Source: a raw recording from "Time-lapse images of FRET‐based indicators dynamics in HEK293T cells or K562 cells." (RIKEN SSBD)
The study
FRET indicators for binding of clustered protocadherins between cells are tested by acceptor photobleaching. Original versus optimized linkers, and matched versus mismatched protocadherin pairs, are compared across one-minute close-ups, each of one donor-acceptor contact.

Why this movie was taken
It is one recording of the matched, optimized-linker condition. Two populations of live human HEK293T cells were transfected separately, mixed and imaged 24 h later: one expresses mouse protocadherin γB2 with the donor mTurquoise2 in EC1, the other γB2 with the acceptor Venus in EC5. Both lack the intracellular domain. Both panels show the same 27.6 x 7.2 µm field: top, cyan, donor (405 nm excitation); bottom, yellow, acceptor excited directly at 515 nm, not a FRET channel. Single confocal plane, 60x, 0.046 µm per displayed pixel; 60 frames about 1.06 s apart, 0 to 62.5 s. Between frames 10 (9.6 s) and 11 (10.7 s), a brief 515 nm pulse was aimed at a 2.8 µm circle (not drawn) centred about 34% from the left and 62% from the top of each panel. Donor brightening there would indicate FRET. Lightly smoothed, fixed contrast per channel, no drift or fading correction; the brightest donor pixels saturate, hiding changes there. Temperature unknown.

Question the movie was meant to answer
Does donor or acceptor signal at the contact change after the bleaching pulse, and if so where and for how long?

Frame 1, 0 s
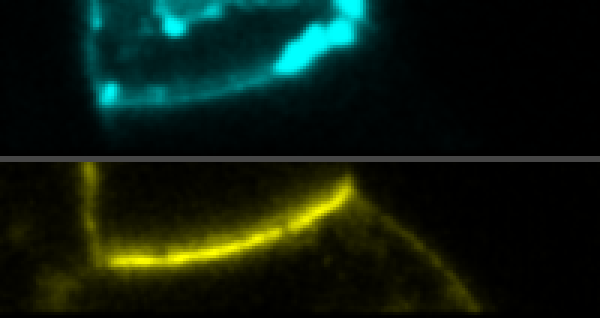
Two HEK293T cells are pressed together and held by protocadherin γB2, an adhesion protein that binds its own isoform on the neighbouring cell. In structural work on clustered protocadherins, partners bind antiparallel through EC1 to EC4, which should bring mTurquoise2 in EC1 of one cell near Venus in EC5 of the other. If the two are close enough, Venus quenches the donor, and destroying Venus should release that donor light.

Before the pulse, both proteins line the same curved border, so the contact is already assembled. Venus-γB2 is concentrated along it and falls off sharply where the acceptor cell's membrane leaves the donor cell. That fits trapping of diffusing molecules by trans binding, although two closely apposed or folded membranes could add some signal. A dimmer Venus line also follows the donor cell's side border, probably a second contact. Small gaps interrupt the main Venus line.

The donor protein is less even: a weak line at the contact, plus saturated masses near its far end and inside the cell, the latter probably γB2 in secretory or endocytic compartments. The pulse will hit the middle of the contact, where donor is dim enough for a rise to register. Colocalization alone does not yet show FRET.

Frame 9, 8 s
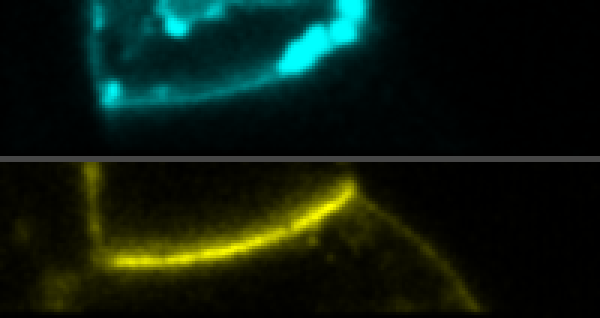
The contact keeps its arrangement over these eight seconds, which is the baseline for judging the pulse. Venus-γB2 stays concentrated along the shared border and donor γB2 keeps its weak line there. Venus fades by about 5%, and the acceptor cell's free membrane dims about as much, so gradual bleaching by the imaging light is likelier than γB2 leaving the contact. The donor line stays flat to within about 1%. Individual molecules may still be diffusing or exchanging partners, since uniform labelling would hide that.

The thin places in the Venus line look deeper or shallower from frame to frame, but averaging shows them at the same positions throughout, one near each end and a weaker one in the middle. They are therefore probably lasting patches with less Venus-γB2, or places where the membrane tilts, rather than noise. None is a complete gap.

Just inside the acceptor cell, faint Venus spots flicker beneath the contact without changing place. They are probably vesicles or small membrane folds that stay put. The donor cell's saturated masses also stay in place. Imaging alone is not visibly unquenching the donor, but FRET remains untested.

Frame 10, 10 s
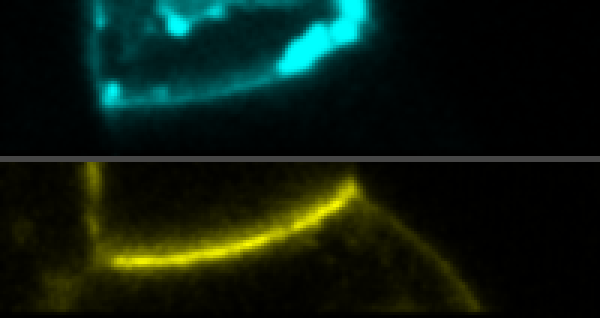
The contact is still in its baseline state, and this is the last view before the pulse (9.6 s by frame timing). Venus-γB2 forms an unbroken bright line through the middle of the border, where the pulse will be aimed. The donor γB2 line beside it is as weak as before. Venus is about 1% dimmer than at 8 s, continuing its slow loss of roughly 0.7% per frame. Since the free membrane fades too, that is probably imaging bleaching and not loss of protein.

The dip toward the far end of the contact sits at the same place in both frames, with Venus about a third weaker than beside it. It could be a small patch with less γB2 or a slight tilt of the membrane. The faint Venus spots just inside the acceptor cell look weaker in this frame but have not moved or vanished, so this is flicker rather than vesicles leaving.

Frame-to-frame variation in the donor line is only 1 to 2%, so a local Venus loss with a matching donor rise should stand out.

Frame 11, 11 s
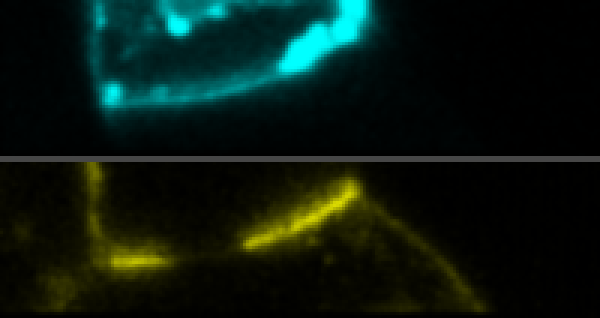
The pulse has destroyed most Venus fluorescence in the middle of the contact, and donor γB2 has brightened in the same stretch, as expected if Venus had been quenching it. Venus there falls to about 12% of its earlier level over a stretch about 3.6 µm wide at half depth, a little more than the aimed circle. The γB2 itself is almost certainly still there: the border keeps its shape and the donor line crosses the stretch unbroken, so this is loss of fluorophore, not of adhesion.

Donor γB2 in the stretch rises by about 24% in this single step, some twenty times the baseline flicker. The rise covers nearly the same length as the Venus loss and falls away beside it, while the donor cell's side border does not brighten, so a focus change cannot explain it. If it is all unquenching, Venus was taking about a fifth of the donor's light here. In other work, strong yellow-exciting light alone raised CFP-type donors by 10 to 15% (PMC3072413), so part of the rise could be such an artefact.

The Venus line just beside the gap is also dimmer, by about a fifth, while the acceptor cell's free membrane hardly changes, probably from pulse light spilling past the circle. Both ends of the gap are still fairly steep, so bleached and unbleached γB2 have mixed little.

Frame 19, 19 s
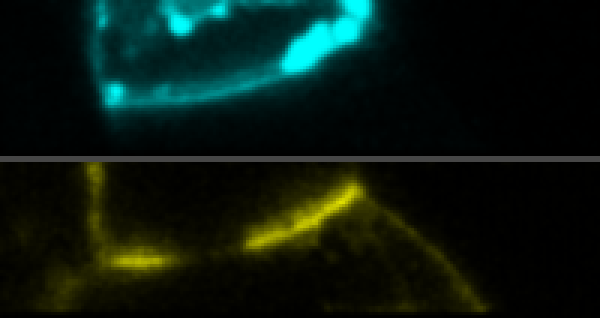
Venus-γB2 is barely moving along the contact. Nearly nine seconds after the pulse the bleached stretch is still almost as dark and as wide, with only slightly softer ends and a faint trace of signal inside that has not grown. A membrane protein diffusing freely at about 0.1 µm²/s would by now have refilled the middle to roughly 30% of the flanks; it stays near 14%. These proteins lack the intracellular domain, so that domain cannot be anchoring them. The hold is more likely extracellular: trans binding, perhaps reinforced by the cis contacts that link protocadherins into arrays. A close relative, γB4 without its intracellular domain, forms ordered zigzag arrays between HEK293T cells in other work (PMC11830823).

Donor γB2 in the bleached stretch has kept its whole gain, about 25% above the level before the pulse, while the line beside it is only a few percent up. A bright donor segment that matches the gap and persists while Venus stays dark is what lasting unquenching predicts. The cells' borders have held their shape, so adhesion appears undisturbed.

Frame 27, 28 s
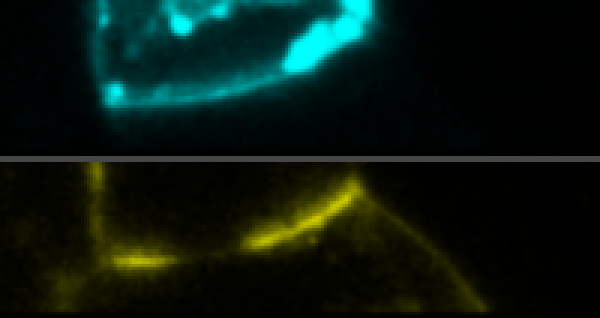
Venus-γB2 remains locked in place along the contact while a small body carrying donor γB2 moves past it. About 17 s after the pulse the bleached stretch is still nearly dark and as wide. Free diffusion at about 0.1 µm²/s, a typical membrane-protein value from other work, would have carried molecules well over 1 µm by now, so movement along this border is much slower.

A very faint Venus thread crosses the gap without strengthening. It could be molecules the pulse spared. Exchange with unbound γB2 would refill the whole gap rather than just its ends, so the lack of filling suggests that bound molecules seldom let go, or that few bright replacements are available.

Donor γB2 in the bleached stretch holds its gain of about 25%. On top of this, a bright donor spot appears near the gap's far end at about 20 s, travels almost 1 µm toward the donor cell's side border within about two seconds, then creeps on slowly and is still there at 28 s. It is probably a vesicle just under the donor cell's membrane, or a mobile cluster; any bleached Venus partner would be invisible. A small Venus spot inside the acceptor cell keeps its place.

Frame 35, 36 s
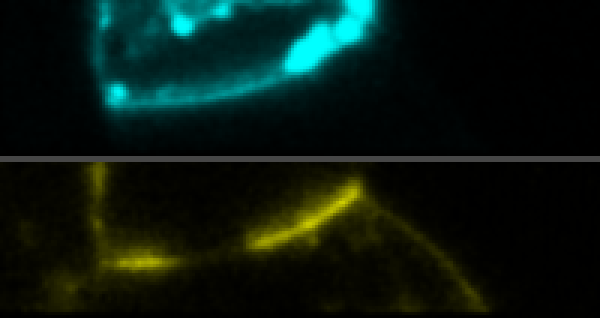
The contact keeps its Venus-γB2 in place, and the bleached stretch is still nearly empty about 26 s after the pulse. Both of its ends have shifted by about 0.1 µm in the same direction, toward the far end of the contact. Molecules diffusing in from the sides would move the ends toward each other, so this is the border shifting as a unit. The donor cell's side border and masses shift the same way, so slow cell movement or drift is more likely than γB2 spreading.

The faint Venus trace inside the gap has not strengthened. The flanking lines have lost another 5% or so, and the acceptor cell's free membrane a few percent, which fits gradual imaging bleaching rather than molecules moving into the gap. Exchange is therefore slow on this timescale, though a small mobile fraction could go undetected.

The bright donor spot in the gap lasts until about 31 s and is then gone, as a vesicle leaving the focal plane or fusing would be. Donor γB2 around it does not follow: the bleached stretch stays about 25% above its level before the pulse, supporting lasting unquenching. Venus spots persist just beneath the contact in the same places.

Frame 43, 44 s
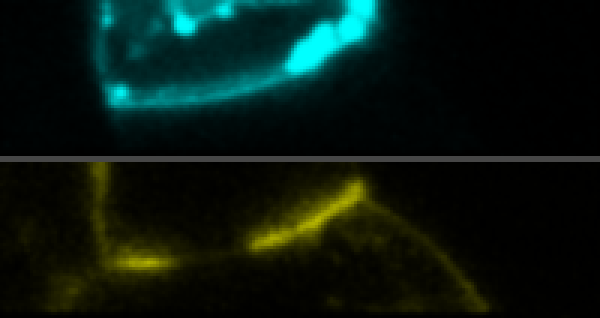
The contact is still holding its Venus-γB2 nearly immobile about 34 s after the pulse. The bleached stretch has not narrowed, and only the faint thread crosses it, no stronger than before. At the typical diffusion rate used earlier, molecules would by now have spread over 2 µm, more than half the width of the gap. Its ends have hardly softened, so most of the bound pool probably moves many tens of times more slowly.

The flanking Venus lines are about 5% dimmer than at 36 s. Since the gap gains nothing matching and the acceptor cell's free membrane has been fading as well, slow bleaching by imaging is likelier than γB2 moving into it.

Donor γB2 still runs brighter through the bleached stretch, about 24% above its level before the pulse, with no sign of decline. Donor light staying high while Venus stays dark fits unquenched donor, and a passing change in the donor cell would be less likely to last this long. The Venus spots beneath the contact remain in place and are fainter only as the rest of Venus fades.

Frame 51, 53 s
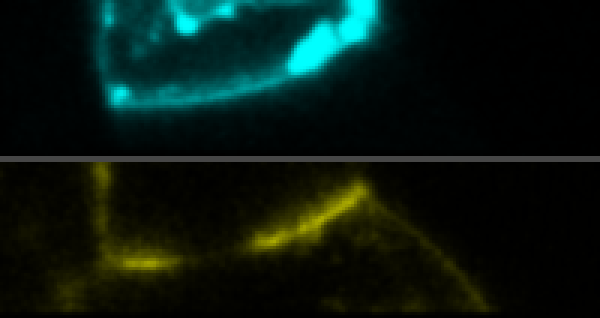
The contact still holds its Venus-γB2 almost fixed about 42 s after the pulse. The bleached stretch remains nearly dark, crossed only by the same faint thread. Both of its ends, the donor cell's side border and its bright masses have edged very slightly toward the far end of the contact, so the cells are probably still creeping or drifting together rather than γB2 flowing into the gap.

The flanking Venus lines are a little dimmer, and so are the acceptor cell's free membrane and the line along the donor cell's side border. A loss shared by bound and free membrane points to gradual imaging bleaching, not to γB2 unbinding at this contact.

Donor γB2 in the bleached stretch is unchanged, about 25% brighter than before the pulse, so quenching is not returning. With Venus still dark and not replaced, none would be expected. The donor's steadiness while Venus fades around it also argues against a focus change.

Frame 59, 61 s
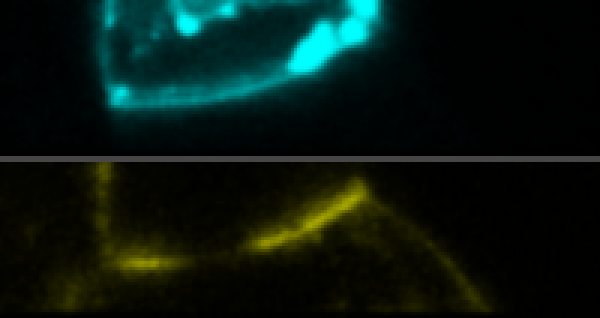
The contact nears the end of the recording much as the pulse left it, with most of its Venus-γB2 still held in place. About 51 s after bleaching, the middle stretch is nearly dark and crossed only by the faint thread. The Venus segment nearer the donor cell's side border seems to taper a little farther into the gap, but its end has varied this much since the pulse, so it is not evidence of spreading. At the typical diffusion rate used earlier, molecules would have spread about 3 µm by now; the slight softening of the gap's ends allows only about 0.001 µm²/s, roughly a hundredfold slower. Trans binding, perhaps with cis arrays, remains the likeliest restraint, but only binding mutants or a mismatched pair could test that.

Donor γB2 is still about 25% brighter in the bleached stretch than before the pulse. The donor answer therefore mirrors the acceptor: both changes are local, begin together and last to the end. Just beside the gap, donor light has crept up by 6 to 7% since before the pulse while Venus there fell by about 40%. Partial unquenching would do this, although slight movement of the nearby bright donor masses could contribute.

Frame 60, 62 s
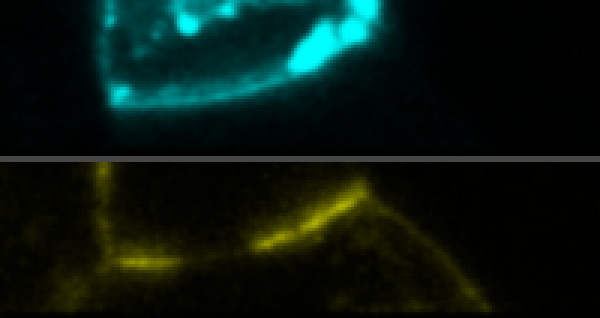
The contact did not measurably change in this last second, so the recording closes with Venus-γB2 still held in place about 52 s after the pulse. The ends of both Venus segments stay where they were, within frame-to-frame variation. The thread across the bleached stretch is still faint, near 15% of the flanking lines, and the dip in the far Venus segment is the same one present since the start.

Donor γB2 still lines the bleached stretch without a break, about 23% brighter than before the pulse. Both answers are now clear as observations: a local Venus loss and a matching local donor gain, each appearing within about a second and lasting to the end, with almost no exchange of bound γB2 in under a minute. FRET between γB2 molecules on the two cells is the likeliest cause. What this single contact cannot exclude is a smaller contribution from light-induced changes in the fluorophores themselves, which a mismatched pair or a donor-only contact would reveal.

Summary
Two HEK293T cells adhere through γB2 protocadherin. If γB2 binds antiparallel through EC1 to EC4, as its crystal structure indicates (PMC5106212), donor in EC1 and Venus in EC5 should lie close across the contact. From 0 to 10 s the contact kept its arrangement: Venus-γB2 was concentrated along the shared border and much weaker on the acceptor cell's free membrane, as expected if trans binding traps it, and donor γB2 formed a weaker, steady line there. By 11 s the pulse had removed almost 90% of Venus from a stretch about 3.6 µm wide, dimmed the nearest flanks by about a fifth and left the border's shape intact. In the same step donor γB2 brightened by about 24% in that stretch. From 19 to 62 s the gap stayed nearly dark and equally wide, so bound γB2 exchanged very little, and the donor gain held at 23 to 30%, highest while a bright donor spot moved through the gap between about 20 and 31 s. Over the whole recording the cells shifted together by about half a micrometre, from slow movement or drift, and unbleached Venus faded gradually, before and after the pulse.

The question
Yes, both signals change, in the same place and to the end. Comparing 10 s with 11 s, Venus was lost from the middle of the contact and did not recover by 62 s. Donor γB2 rose in the same stretch in a single step, some twenty times its baseline flicker, and stayed up for the remaining 52 s. The donor cell's side border did not brighten, which rules out a general focus or lamp change. The direction, place, timing and persistence fit unquenching, with Venus taking about a fifth of donor light. The main caveat is that yellow-exciting light alone raised CFP-type donors by 10 to 15% in other work (PMC3072413), and bleached Venus might also convert to a bluer form. In companion recordings the same kind of pulse gave a local rise of about 50% at two other optimized contacts and about 12 and 22% at two with original linkers. A rise that differs this much is hard to explain by a fixed light effect, but this contact sits near the original-linker range, so it alone does not show the benefit of optimization. A mismatched pair or donor-only contact would settle how much is FRET.

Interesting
1. Venus-γB2 hardly moves although it lacks the intracellular domain. The gap's ends soften as if molecules diffused at only about 0.001 µm²/s, roughly a hundredfold below free membrane proteins. Extracellular trans binding with cis arrays could hold it; γB4 without its intracellular domain forms ordered arrays between HEK293T cells (PMC11830823). Low mobility is fairly certain; the cause is a guess. Bleach contact and free membrane side by side, using cis- or trans-interface mutants.

2. Donor and Venus do not match along the contact: donor γB2 masses near its far end, and a bright spot at the opposite corner, have no proportionate Venus. They could be intracellular stores or membrane folds with unpaired γB2. The mismatch is clear despite saturation; its meaning is uncertain. Surface-only labelling, compartment markers and z-stacks would separate these.

3. A bright donor spot crosses part of the bleached stretch at about 20 to 31 s, moving almost 1 µm in two seconds and then nearly stopping, while bound Venus-γB2 stays fixed. It may be a vesicle under the donor cell's membrane or a mobile, unbound cluster. The movement is clear; its identity is not. By contrast, Venus spots just inside the acceptor cell keep their places throughout. Faster volume imaging with endosome and secretory markers, with and without endocytosis inhibition, would test this.

